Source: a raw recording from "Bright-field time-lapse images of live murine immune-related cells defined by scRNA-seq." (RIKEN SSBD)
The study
Single live mouse cells were filmed in bright field, then isolated by an automated cell picker and profiled by single-cell RNA sequencing, which gave each cell its type. One set covers three cell lines (T cell, leukemia, hematopoietic progenitor); the other covers primary peripheral blood mononuclear cells (CD4+ T, CD8+ T and B cells).

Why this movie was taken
It is one of many in the primary blood set, collected to pair each cell's live images with its sequenced type. It shows one cell typed as CD4+ T. No treatment, stimulus or control is recorded; medium, temperature and substrate are unknown. Nikon Ti2-E inverted microscope, 20x objective, one focal plane, one greyscale panel. There is no reporter: brightness is optical contrast and depends on focus. 30 frames, 1 min apart, 0 to 29 min. The field is a 32 x 32 µm crop, apparently re-centred on the cell in each frame (inferred), so travel across the dish cannot be read. Frames were enlarged 4x (bicubic) to 400 x 400 pixels, 0.08 µm per pixel, so fine detail is limited; contrast is fixed and no frames were dropped or averaged.

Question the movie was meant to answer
What do the outline, size and internal texture of this cell look like in bright field over 29 min, and do they change?

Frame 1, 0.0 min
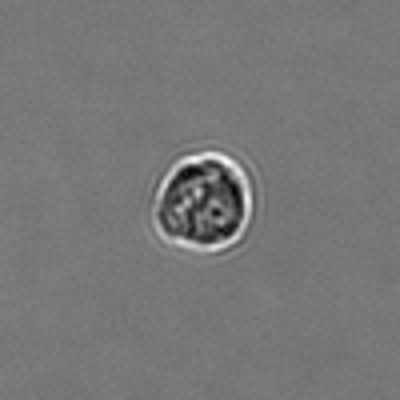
This is a single mouse blood lymphocyte, typed as a CD4+ T cell by its RNA rather than by anything visible here. In resting T cells generally, a nucleus packed with condensed chromatin fills most of the volume, leaving a thin shell of cytoplasm with a few mitochondria and the centrosome. A contractile actin cortex keeps the circulating cell compact, and active ERM proteins tether it to the membrane and help hold leukocytes symmetric until a chemoattractant transiently dephosphorylates them (PMC7073024). The cell then polarises, with a protruding front and a trailing uropod. With no stimulus recorded, the movie asks whether outline, size and texture hold steady over half an hour.

At the start the cell is compact and has no front or rear, but it is not a sphere: it measures about 8.5 by 7.6 µm including its bright refractive rim, with a shallow notch at one edge and a flatter side ending in a blunt corner. That size fits a small, probably resting lymphocyte rather than an enlarged blast. The continuous edge, without blebs or a spread lamella, suggests an intact membrane under cortical tension, and the corner and notch hint at local differences in that tension or at an underlying nuclear contour. The coarse interior mottling probably mixes chromatin clumps with overlying organelles, but bright field cannot assign individual spots. No neighbouring cell touches it.

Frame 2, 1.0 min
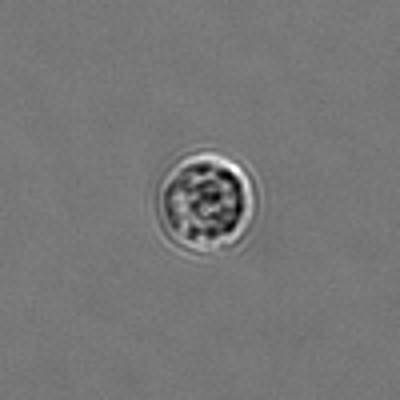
The cell now presents a rounder outline. The flatter side, blunt corner and shallow notch seen a minute ago are gone. Its mean diameter reads about 7.6 µm against 8.0 µm before, but the rim is also much dimmer, so this is no evidence that the cell shrank. One explanation is that the actomyosin cortex evened out its tension, which lymphocyte cortex can do within seconds to minutes. Another is that a loosely attached cell rolled and now shows a different profile.

The interior mottling has been replaced wholesale, with a new dark central patch and dark clumps along the edge. Turning the earlier pattern through any angle in the image plane does not reproduce the new one, so a simple flat spin is not supported; rolling out of the plane, the nucleus turning inside the cell, moving organelles and surface folds, or the focal shift suggested by the dimmer rim all remain possible. Condensed chromatin would not be expected to reorganise so completely in a minute. A small new irregularity in the lower edge may be a surface fold or ruffle, but it is too slight to call a protrusion. The cell remains unpolarised.

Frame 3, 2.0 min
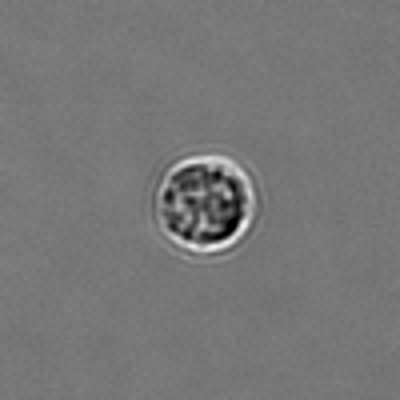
The cell stays compact while its contents again appear in a new arrangement. Its diameter is about 7.8 µm and its outline nearly circular, as expected if its volume and cortical tension are steady, although one focal plane measures neither. The small irregularity in the lower edge has smoothed away, so it was at most a brief surface fold, or one turned out of view, and not the start of a protrusion.

Inside, the central dark patch is no longer recognisable, and a thick dark crescent now lies against the lower right edge, under the brightest stretch of rim. A second near-complete change of pattern under a stable outline is too fast for chromatin remodelling, but it is not a flat spin either, since no in-plane turn restores the earlier pattern. Tumbling out of the plane, moving organelles or microvilli, which cover lymphocytes generally, and small focal shifts could all alter the mottling. The crescent may mark denser material lying off-centre or may be partly the optical partner of the bright rim. The cell shows no polarity, blebbing or spreading.

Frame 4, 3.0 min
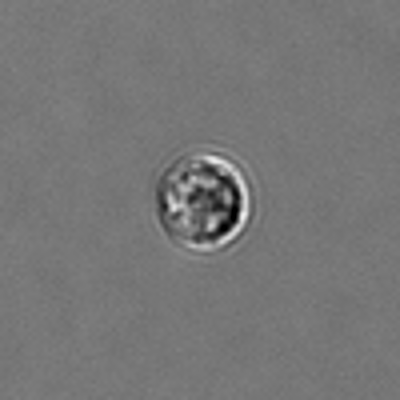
The cell stays compact and unpolarised, and the contrast between its two sides deepens. The left rim, already the dimmer one in every frame so far, has nearly vanished from upper to lower left, while the right margin keeps its rim with the dark crescent just inside. The left boundary is still a continuous thin edge with nothing extending past it, so there is no sign of a membrane breach, a bleb or a spreading front. The cell measures about 7.3 by 7.8 µm, and the lost rim could account for the narrower width, so shrinkage is not shown.

Because the same side has been dim throughout while the contents changed, uneven illumination, or a tilted or unequal height of the edge, is a likelier cause than a change on one side of the cell; a small focal shift could have deepened it now. The crescent stays on the same side and reaches further up the margin, under the bright rim, while the finer mottling rearranges again. It may therefore be partly optical rather than dense material, and its persistence says little about whether the cell is turning.

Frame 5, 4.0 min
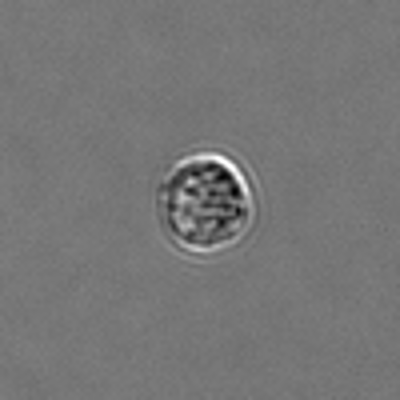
The cell has lost its near-circular profile. Its upper right side has flattened into a blunt corner at the right margin, and a small bump, under 1 µm, sits outside the dark left edge. The cell still measures about 7.5 by 8 µm, so its shape changed without clear swelling. The cortex may have become locally slacker or tighter, or the cell may have turned an existing irregularity into view; a flat side and corner were also present at the start. The bump could be a surface fold, a cluster of microvilli, a tiny bleb or adhering material, and one frame cannot show that it is a growing protrusion.

The lower right crescent has broken up, leaving dark clumps under the flattened side and its bright rim. The rim has returned at the upper and lower left, which fits a change of focus, but it is still missing at the middle of the left side, just where the bump lies, so the bump sits on the least readable stretch of edge. The new parallel interior bands are too near the resolution limit to assign to organelles.

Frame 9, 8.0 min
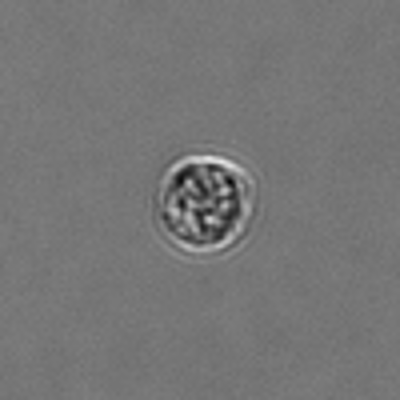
The T cell keeps changing its profile without polarising. The corner present at 4 min softens and the lower left side straightens at 5, the cell is almost perfectly circular by 6 min, and it becomes slightly angular again by 8 min, while its diameter stays near 7.6–8.2 µm. This reversible minute-scale change fits small fluctuations in cortical tension, or an uneven, loosely held cell turning. The left bump was gone by 5 min, so it was not a growing protrusion.

The left stays the weakest part of the edge from 5 to 8 min and the brightest part stays at the top and upper right, which fits a fixed unevenness in illumination or tilt better than one patch of cortex travelling. On top of that, the lower pole also loses its rim briefly at 5 min. A compact dark spot left of centre at 5 and 7 min has no clear counterpart at 6 or 8, so it may be a dense organelle passing through focus, but its identity cannot be followed.

Now a pale, double-edged zone up to about 1 µm wide separates the dark contents from the normally bright right margin. It could be a cytoplasmic cap beside an off-centre nucleus, a membrane fold or a shallow bleb.

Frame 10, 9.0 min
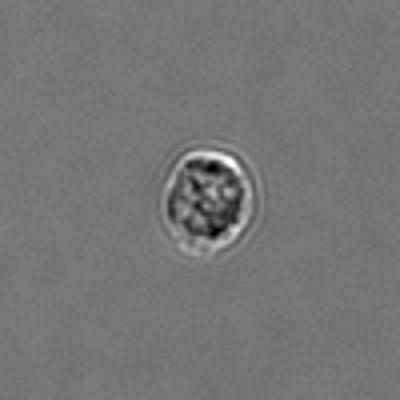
The T cell now has a distinct upright axis, stretching to about 8.5 µm while narrowing to about 7.2 µm, slightly more elongated than at its uneven start. The projected area is nearly unchanged, so the cell has probably been reshaped or turned to show a longer profile, with no sign of swelling.

The extra length lies at the lower pole, where a pale, faintly edged cap about 1 µm deep extends beyond the dark contents. The pale zone on the right has narrowed, so the same cap may have turned or spread into this position, or that one may have flattened as a new one formed. The cap contains small dark spots, perhaps organelles or surface folds, which fits cytoplasm beside an off-centre nucleus or a ruffled protrusion better than a smooth, fresh bleb, usually organelle-free.

Local cortical weakening or actin-driven protrusion could push such a cap out. It might be early polarisation, but one frame cannot distinguish a front from a uropod or show that it will last.

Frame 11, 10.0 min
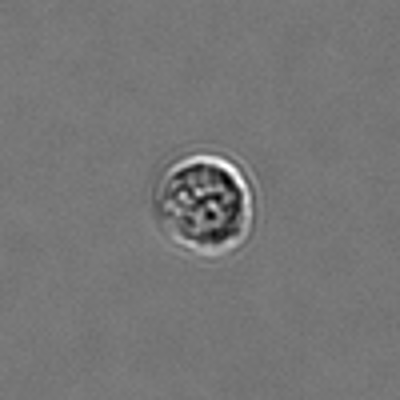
The T cell has largely given up its elongation within a minute, measuring about 7.3 by 8.2 µm, but it has not fully lost the cap. The lower pole is now smooth and free of small dark spots, yet a pale zone about 1 µm deep still separates the dark contents from its edge. The cap has therefore shortened and smoothed, with no sign yet of a front or uropod. An actomyosin cortex could have drawn a brief protrusion partly back in, or the cell may have turned it partly out of profile.

Small bright spots reach the left edge, where the rim is almost lost. That side was already the dim one at 8 and 9 min, so this is not the irregular region arriving from the lower pole, and it gives no support for steady turning. The upper right rim stays bright, as before. A compact dark spot sits near the centre again, resembling those at 5 and 7 min, but its identity remains unknown.

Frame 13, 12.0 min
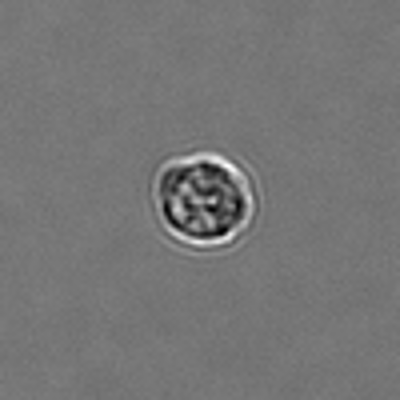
The T cell keeps deforming without committing to a front and rear. Its longer axis switches to roughly horizontal at 11 and 12 min, at about 8.3–8.5 by 7.4 µm, so a mild elongation is redirected at nearly constant projected size.

At 11 min a pale zone about 1 µm deep lies between the dark contents and the lower right margin, next to the pole where the cap stood at 9 and 10 min. A pale cap has thus been present on the right or lower side in every frame from 8 to 11 min, which could be one cytoplasmic cap shifting its position or neighbouring patches of cortex yielding in turn. By 12 min it has mostly closed, leaving a small kink at the lower right. On the opposite side the granular left margin bulges slightly at 11 min, and by 12 min a continuous rim encloses it and a rounded shoulder stands at the upper left, set off from the top by a shallow dip. Uneven cortical tension could pinch the surface this way, or turning may have brought an existing contour into profile.

The central dark spot is lost by 11 min, and the mottling becomes coarser at 12, which a focus change could also cause.

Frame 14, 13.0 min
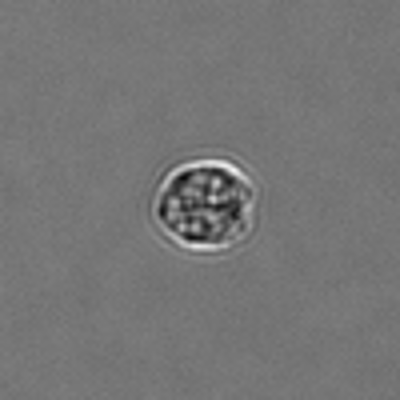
The T cell keeps its mild elongation, about 8.5 by 7.4 µm, but its irregular surface is now on the opposite side. The upper left shoulder and dip present at 12 min have smoothed into a continuous rim, so they were not a growing protrusion. The right margin has instead become weakly bounded and granular, with a shallow inward dip and a pale zone about 1 µm wide outside the dark contents.

This zone resembles the ones on the right at 8 min and lower right at 11, and could be off-centre cytoplasm with organelles, or a ruffled patch of membrane. A single region circling the cell is unlikely, since the shoulder lay on the far side only a minute ago; separate cortical patches loosening and tightening in turn, or a cell tumbling out of the focal plane, fit better. The right side is also where the rim is normally bright, so a cap is easier to notice there than on the dim left. The mottling is again rearranged, and no stable front or uropod has formed.

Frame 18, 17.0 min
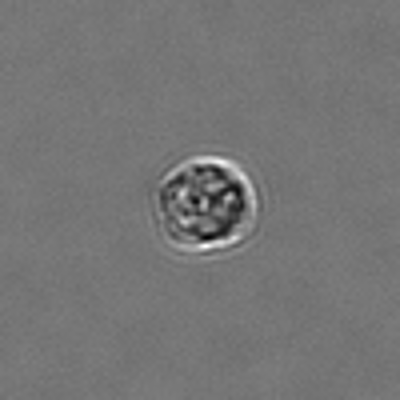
The T cell gradually rounds, from about 8.2 by 7.5 µm at 14 min to 8 by 7.5 at 16, and is drawn out again to about 8.2 by 7.6 at 17, while small cytoplasmic or membrane caps keep coming and going without setting up a front and rear. The granular right margin is sealed by a smooth rim at 14 min. A shallow dip and pale cap appear at the upper right at 15, disappear at 16, and a pale cap up to about 1 µm deep lies at the right to lower right at 17. Brief cortical loosening followed by actomyosin retraction could do this, as could tumbling. Blebs in actin-weakened T cells take about 20 s to expand and 30 s to retract (PMC7028084), so one-minute sampling could miss whole cycles.

The left edge is weak throughout, almost open at 14 and 16 and thinly rimmed at 15, so it marks the constant dim side and not another cap. Dark material stays along the right side from 14 to 17 min, usually just under the bright rim, so some of it is probably optical. The interior keeps a partial resemblance between 16 and 17 min, which argues against a full tumble in that minute. A compact dark spot recurs at 14, 16 and 17, but its identity remains unproven.

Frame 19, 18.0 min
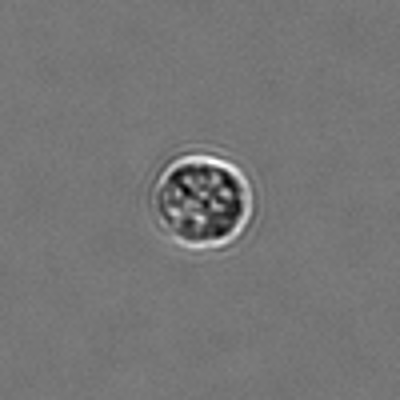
The T cell draws back or turns away its lower right cap within a minute and returns to a compact, nearly circular form, about 8 by 7.5 µm. The dark contents now reach almost to a smooth, even rim where the pale zone stood at 17 min, so this was another short-lived cap and not the start of a front or uropod. Actomyosin retraction would fit that speed, but so would tumbling. The slightly smaller profile is within the earlier range and does not show volume loss.

The left side has a thin but more nearly complete rim, leaving its weakest stretch at the lower left, and a very shallow dip marks the lower edge. The interior is now broken into separate pale patches among dark clumps, including a short dark bar near the centre. Clumped chromatin overlain by organelles could look like this, but a small focal shift could sharpen the pattern, and the compact dark spot cannot be matched to either the bar or the neighbouring dark spots.

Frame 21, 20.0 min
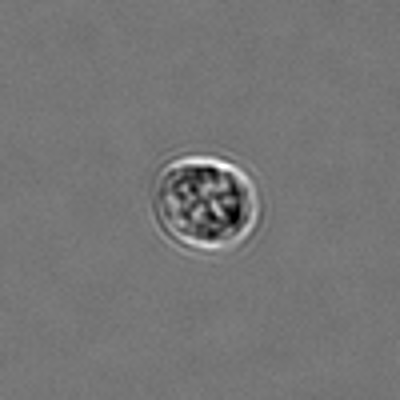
The T cell again pushes a shallow cap out of its compact outline, and this one shows on the same side in two successive frames. At 19 min the right side is drawn into a blunt corner, with a pale zone under 1 µm wide and a small bright spot between the dark contents and the rim. By 20 min the corner has softened into a rounded end of a mild oval, about 8.4 by 7.2 µm, and the zone remains. Projected area stays in its earlier range, so this suggests reshaping or turning without swelling.

Local cortical loosening could let cytoplasm gather beside an off-centre nucleus, though two frames are too few to call this a front or uropod. A dark mass beside a pale patch lies at the lower right in both frames and may be the same feature moved slightly up the right margin. As a whole, though, the two interior patterns match little better than unrelated frames, so this one feature is weak evidence for modest turning. The left rim stays weak, and at 20 min the lower right joins it.

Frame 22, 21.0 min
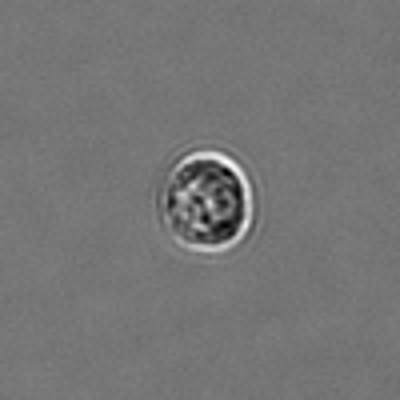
The T cell gives up its right-hand cap within a minute and switches its long axis by about a right angle. The mild oval of 20 min, longest from side to side, is now upright at about 8.1 by 7.3 µm. The right side is flattened under a thick, continuous rim with dark contents almost against it, so the cap visible at 19 and 20 min did not become a lasting front or uropod. Actomyosin retraction there, with cytoplasm displaced elsewhere, could do this, as could the cell turning to show another profile. The narrower width partly reflects the faded left rim, so volume loss is not shown.

The left margin remains the weak one and looks granular, with a dark spot right at the edge, while the weak stretch at the lower right has sealed. A dark mass still lies at the lower right under the bright rim, but the mottling around it has rearranged, so it does not show that the contents merely turned.

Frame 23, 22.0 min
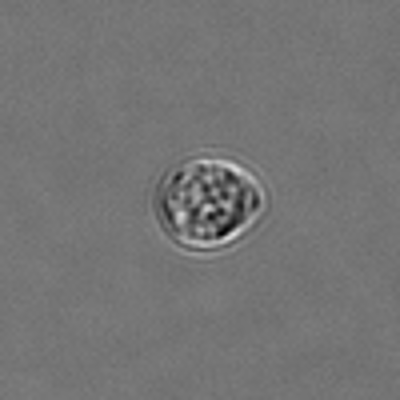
The T cell now tapers to a blunt point on the right, the side that was flat and tightly rimmed a minute ago. Its long axis swings back to roughly horizontal, about 8.3 by 7.1 µm. The projected area is similar, so the cell was probably reshaped, or turned into a new profile, without swelling.

The tip holds a cap nearly 2 µm deep, the deepest so far, where a small dark body is separated by a pale band from a dark arc that may be the edge of the nucleus. An actin-driven protrusion or cytoplasm squeezed past an off-centre nucleus could form this. The contents and continuous rim argue against a smooth, fresh bleb, but not against a uropod, which in polarised T cells generally carries organelles. It is the most polarised shape yet, but one frame cannot show direction or persistence.

The finer mottling and thinner rim suggest a focal shift, so the new texture need not mean chromatin change.

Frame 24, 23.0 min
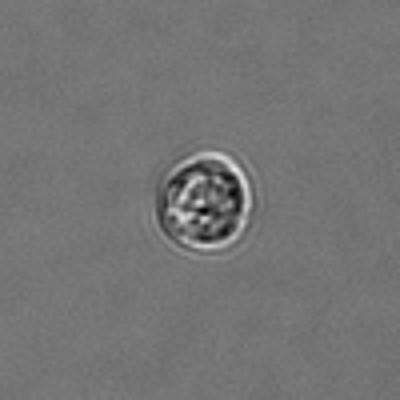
The T cell loses its pointed end within a minute, so the deepest cap so far was not a lasting front or uropod either. The right side is again broadly rounded under a thick, continuous rim, with dark contents close against it and no small dark body set apart. The cell measures about 7.5 by 7.9 µm, a similar projected area, so it probably redistributed its contents, or turned, without losing volume.

Actomyosin contraction could have pulled the tip in and pushed cytoplasm elsewhere. A shallow grey cap, under 1 µm deep, now lies beneath the slightly drawn-out upper pole, beside a flattened upper left side. It could be a new cap, or the same one shortened and turned out of profile; one-minute sampling cannot tell.

The interior now shows a pale curved band and a central dark bar like that at 18 min. The coarser mottling comes with a thicker rim, so focus probably contributes and chromatin change is not shown.

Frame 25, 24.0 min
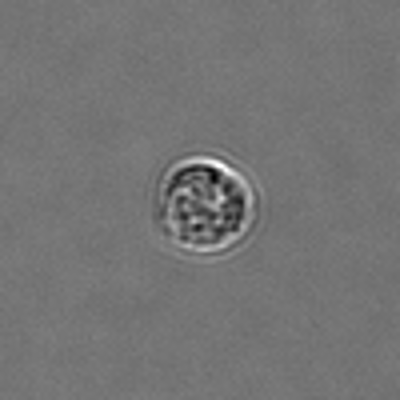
The T cell draws in or turns away the shallow cap at its upper pole within a minute, and settles back to a nearly circular form of about 7.6 by 7.8 µm. Dark contents now lie in an arc directly under the upper rim where the grey zone stood at 23 min, so this cap did not last either. The flattened upper left side has rounded out, while the upper right has become flatter with a slight dip, and the right margin below it is pale again. Cortical tension may have shifted from one side to the other, although a small turn would look similar.

At the lower left the rim is weak, and small dark spots sit outside a pale inner band. This could be a thin fringe of surface folds or cytoplasm, but the left is the cell's constant dim side and the rim as a whole has been fainter since 22 min, so a slightly defocused edge could look the same. The central dark bar is gone and the mottling is finer, which turning or focus could explain. The dark arc may be the nuclear edge, but its place beneath the brightest rim suggests a partly optical origin.

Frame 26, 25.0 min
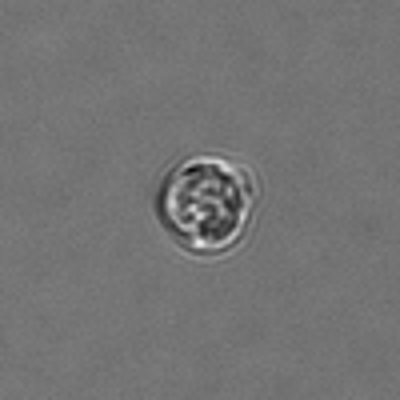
The T cell raises a small bump on its upper right, the side that was flattened and slightly dipped a minute ago. The bump is about 2.5 µm long and stands less than 1 µm outside the bright rim, with a thin, faint outer edge and a dark spot inside. The main rim continues beneath it, unlike in most earlier caps, which suggests a thin membrane fold, a ruffle or a small bleb overlapping the body. Local cortical loosening or actin-driven protrusion could produce it, but turning could also bring an existing fold into profile.

On the left, the scattered spots outside the pale inner band have given way to a smooth dark crescent with the pale band inside it. Other lymphocytes in this set show the same dark-outside, pale-inside edge, sometimes around the whole cell, where focus has changed, so here it is most probably a defocused left edge and not a shelf of cytoplasm. The body inside the bright rim is about 6.7 by 7.4 µm, but including the bump and crescent the cell still spans nearly 8 µm, so volume loss is not shown. The mottling has rearranged again. The bump alone gives no clear front or rear.

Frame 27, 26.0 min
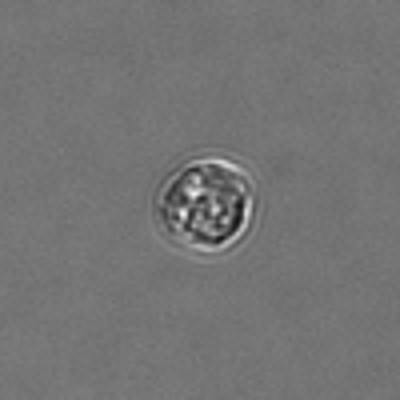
The T cell loses the distinct upper right bump within a minute and returns to a nearly circular form about 7.5 µm across, so this projection was no lasting front either. The main rim no longer passes beneath a separate outer edge. Instead, a grey, finely streaked zone reaches a blunt shoulder with a weak rim at about the bump's former position. The fold or bleb may therefore have been taken into the body as cytoplasm filled in behind it, although retraction or turning remains possible.

On the left, the smooth crescent and the pale band inside it have given way to small dark and bright spots reaching a weak lower left margin. So quick a switch on the cell's constant dim side fits a small change of focus at that edge, and it does not show that cytoplasm moved there. A thick dark arc lines the lower right, perhaps dense nuclear material but accentuated by the bright rim beside it. With the whole pattern rearranged, turning or a focal shift could contribute, and chromatin change is not shown.

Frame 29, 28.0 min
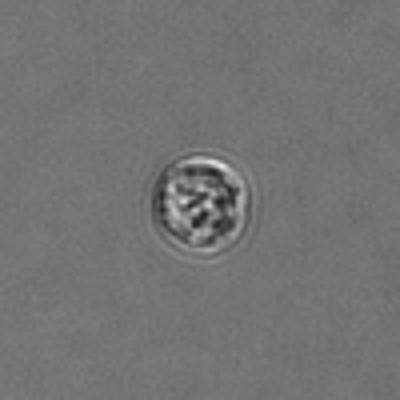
The T cell smooths its surface again and becomes nearly circular, about 7.4 by 7.7 µm, still without a front or rear. At 27 min the blunt upper right shoulder is gone. Shallow dips instead mark the upper left and upper right, with only a faint rim along the left. By 28 min both dips have filled out. Cortical tension evening out around the cell would do this, although turning could carry the dips out of profile.

A pale zone, less than 1 µm wide, now separates the dark contents from the right margin, perhaps cytoplasm beside an off-centre nucleus. On the left, a thin dark edge with a pale band inside resembles the crescent at 25 min. Its return on the same side, with the rim fainter all round, supports a slightly defocused edge as the cause. The compact central spot at 27 min gives way to short dark bars by 28, so turning or focus could again account for the changed texture.

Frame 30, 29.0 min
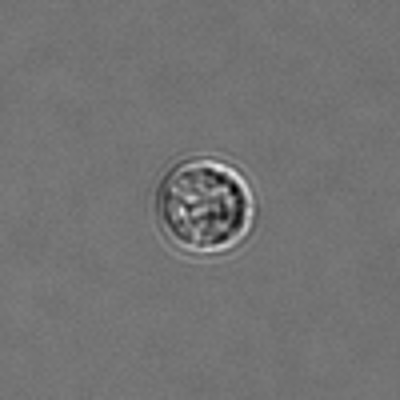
The T cell ends the movie rounded and unpolarised, about 7.4–7.6 µm across, after losing its right-hand pale zone within a minute. A thick, continuous rim now bounds that side, with a beaded dark arc directly beneath it from the top to the lower right. The cortex may have drawn a thin cytoplasmic cap back against the nucleus, or the cell may have turned. The arc could include condensed chromatin at the nuclear edge, but the bright side of this cell has pointed to the right or upper right in every frame, so a fixed optical bias probably makes much of it.

Over 29 min, the projected size has shown no sustained change beyond a slightly smaller reading in the last few minutes, when the rim was fainter and the edge harder to place. Caps and mild elongations have come and gone, consistent with an intact cell whose cortex fluctuates without committing to a front and rear. The interior pattern is rearranged once more. Flat spinning does not explain that, while tumbling, organelle movement and focus remain inseparable, so chromatin remodelling is not shown.

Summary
This cell, typed as CD4+ T by its RNA, behaves as a small, intact and unpolarised lymphocyte. In such cells generally, a contractile actomyosin cortex encloses a thin layer of cytoplasm around a large nucleus, so local changes in tension can reshape the surface without changing volume; resting human blood T cells are likewise already close to round (PMC12457651). The cell starts about 8.5 by 7.6 µm with a notch and a flatter side (0 min), rounds up by 1 min, flattens again at 4, and is nearly circular at 6. Mild elongations follow at 9, 11–13 and 20–22 min, with the axis changing direction. Pale caps, probably cytoplasm or membrane folds, appear on the right or lower side at 8–11, 13, 15, 17, 19–20 and 22 min; the deepest, nearly 2 µm at 22, is gone by 23. A bump at 25 min is lost by 26. The cell ends rounded at 29 min. No cap became a lasting front or uropod. Cortical fluctuation is my preferred explanation, but a loosely held, uneven cell tumbling could produce much of this.

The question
The movie answers this partly. The outline is clear: compact and often near-circular (1, 6, 18, 29 min), with brief, reversible departures (9, 20–22, 25 min) and no lasting polarity. A CD8+ T cell filmed on the same plate, by contrast, repeatedly stretches out with a long tail. Size shows no sustained change: diameters stay near 7.5–8 µm, reaching about 8.5 by 7.2 µm when elongated, with similar projected area. The last four minutes read about 7% smaller in area, but the rim is fainter from 22 min on, so that may be focus. One focal plane cannot measure volume. The texture is coarse, dark and pale mottling that is rearranged in nearly every frame: successive minutes resemble each other little more than frames far apart, apart from partial carry-over at 10–11 and 16–17 min. Turning the pattern in the image plane does not restore it, so a flat spin is not the cause. Whether tumbling, organelle movement, surface folds, chromatin or focus is responsible is not answered.

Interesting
1. The cell makes shallow caps that last from one frame to a few. From 10 to 16 min the right margin alternates almost every minute between a pale zone and a bright sealed rim, possibly a cycle near two minutes that one-minute sampling barely catches; the statistics are suggestive only, and caps are easier to see on this bright side. This could be basal cortical activity or weak, unsustained polarisation. I am fairly sure that the profile changes, but unsure that the cortex drives it. Blebs in Arp3-depleted T cells expand and retract within about a minute (PMC7028084), so imaging actin and membrane every few seconds in 3D, with and without a myosin II or Arp2/3 inhibitor, would separate protrusion from turning.

2. The interior is rearranged between successive minutes while the outline stays compact. Out-of-plane tumbling, moving organelles or surface folds seem more plausible than chromatin remodelling, with low to moderate confidence. Labelling the nucleus, centrosome and surface, with fast z-stacks and fixed-cell controls, would distinguish these from focal drift.

3. Dark arcs lie beneath a bright right rim while the left rim is weak, with the bright side pointing to the right or upper right in all 30 frames. Two other CD4+ T cells, on other plates, also keep a bright edge within a similar range of directions, whereas the CD8+ cell on this plate does not, so the bias may depend on where the cell lies in the well. Uneven illumination or tilt is the likely cause, and the late dark crescents on the left are probably defocused edge; confidence in an off-centre nucleus is low. Rotating the dish, imaging beads and adding a nuclear dye would settle it.

